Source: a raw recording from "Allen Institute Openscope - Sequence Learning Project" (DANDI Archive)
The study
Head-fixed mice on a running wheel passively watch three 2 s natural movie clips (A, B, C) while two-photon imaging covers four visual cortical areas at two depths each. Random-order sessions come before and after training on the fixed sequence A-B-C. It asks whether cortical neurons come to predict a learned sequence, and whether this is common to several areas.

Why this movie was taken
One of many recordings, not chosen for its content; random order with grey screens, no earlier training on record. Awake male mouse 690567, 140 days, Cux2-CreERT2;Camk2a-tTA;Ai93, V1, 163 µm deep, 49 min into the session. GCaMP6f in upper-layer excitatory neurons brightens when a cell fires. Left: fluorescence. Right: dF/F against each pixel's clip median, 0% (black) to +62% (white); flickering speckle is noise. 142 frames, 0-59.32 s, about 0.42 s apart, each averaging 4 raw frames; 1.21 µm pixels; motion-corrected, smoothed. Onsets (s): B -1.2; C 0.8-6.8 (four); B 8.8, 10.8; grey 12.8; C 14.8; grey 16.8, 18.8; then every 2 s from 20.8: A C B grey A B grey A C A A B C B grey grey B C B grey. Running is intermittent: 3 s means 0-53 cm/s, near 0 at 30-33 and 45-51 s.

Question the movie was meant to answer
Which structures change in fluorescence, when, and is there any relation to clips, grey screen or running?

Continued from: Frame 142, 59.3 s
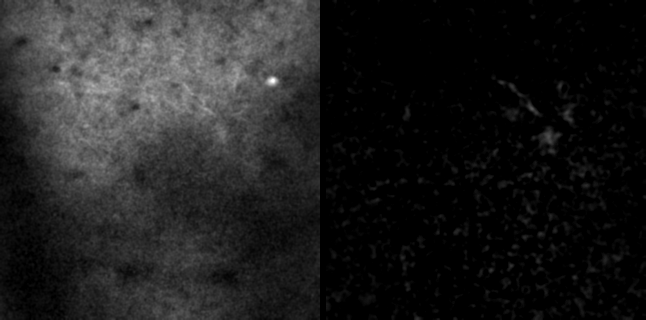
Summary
Layer 2/3 pyramidal neurons fired sparsely, in brief bursts that GCaMP6f reports as jumps in dF/F fading within about a second, while most of the population stayed quiet. The turnover is partly a replay: several individual neurons returned at the same moment of the same clip. The clearest, at the upper left, fired 1.9-2.0 s into seven of nine Cs. A lower neuron fired 1.3 s into B at 10.1, 26.1 and 58.1 s, a base neuron 0.6-1.0 s into B at 9.7, 31.6 and 53.4 s, and one right of the dim region 1.2-1.5 s into B at 0.0, 26.1, 44.2 and 54.3 s. An edge neuron fired early in four Cs. Each also skipped showings. One bright neuron instead burst in grey, from 13.9, 17.7, 33.7 and 50.1 s and again at 19.8 s, filling its dendrites and holding somatic signal for seconds. A border neuron with converging branches joined at 19.8, 34.1 and 50.9 s. At 19.8-21.0 s many cells and the neuropil rose together. Background rose from about 0.5 to 1.5 s into B and fell by 1.7 s.

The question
Largely answered for clips and grey, weakly for running. Clips: 50 of 144 active spots followed the stimulus order better than 99% of shuffled orders, against 8 of 144 background positions, so clip-locking is real, though unreliable per showing. In other mouse V1 work, natural movies also evoke sparse episodes fixed in time but variable in gain (PMC8397750). Grey: the bright neuron burst 0.9-1.3 s after four of five clip-to-grey switches followed long enough, but not in the 26.8 s grey. Running: clip-timed firing, a grey burst and background rises occurred with the mouse still (31.6, 46.7-50.1 s), so running is not required. Numbers of active spots correlated modestly with 3 s mean speed (rank correlation 0.44, 20 bins), but the 18-24 s volley and the clips are mixed into that.

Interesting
1. The late-C neuron fired whatever came next: B, C, A or grey. It therefore reports a feature at the end of C, not a prediction of the next clip, as expected before training. Many more repeats, with C cut short or its last frames moved earlier, would show which image drives it.

2. The bright neuron's grey bursts start after a fairly consistent delay. This could be release from clip-driven inhibition, a response to sustained uniform light, or an internal state. I am moderately sure of the association and unsure of the cause. Vary grey duration and luminance over many trials, with pupil and running recorded. Its dendrites, like the border neuron's, clear before the soma; in the border neuron the branches weaken while the soma is still rising or holding. Faster calcium handling in thin processes is likely; faster volumetric imaging would exclude local events and focus.

3. The background has two probable parts. One adds similar raw signal to dark and bright tissue and follows each clip, in this field and in another area of the same mouse, as stray screen light would. The other is larger in bright tissue, stronger during clips than grey, and peaks at 21.0 s, as neuropil activity would; V1 neuropil is known to be visually driven and coherent over 200 µm (PMC5519560). Replaying the clips with the laser off, then with the objective shielded, would separate them.

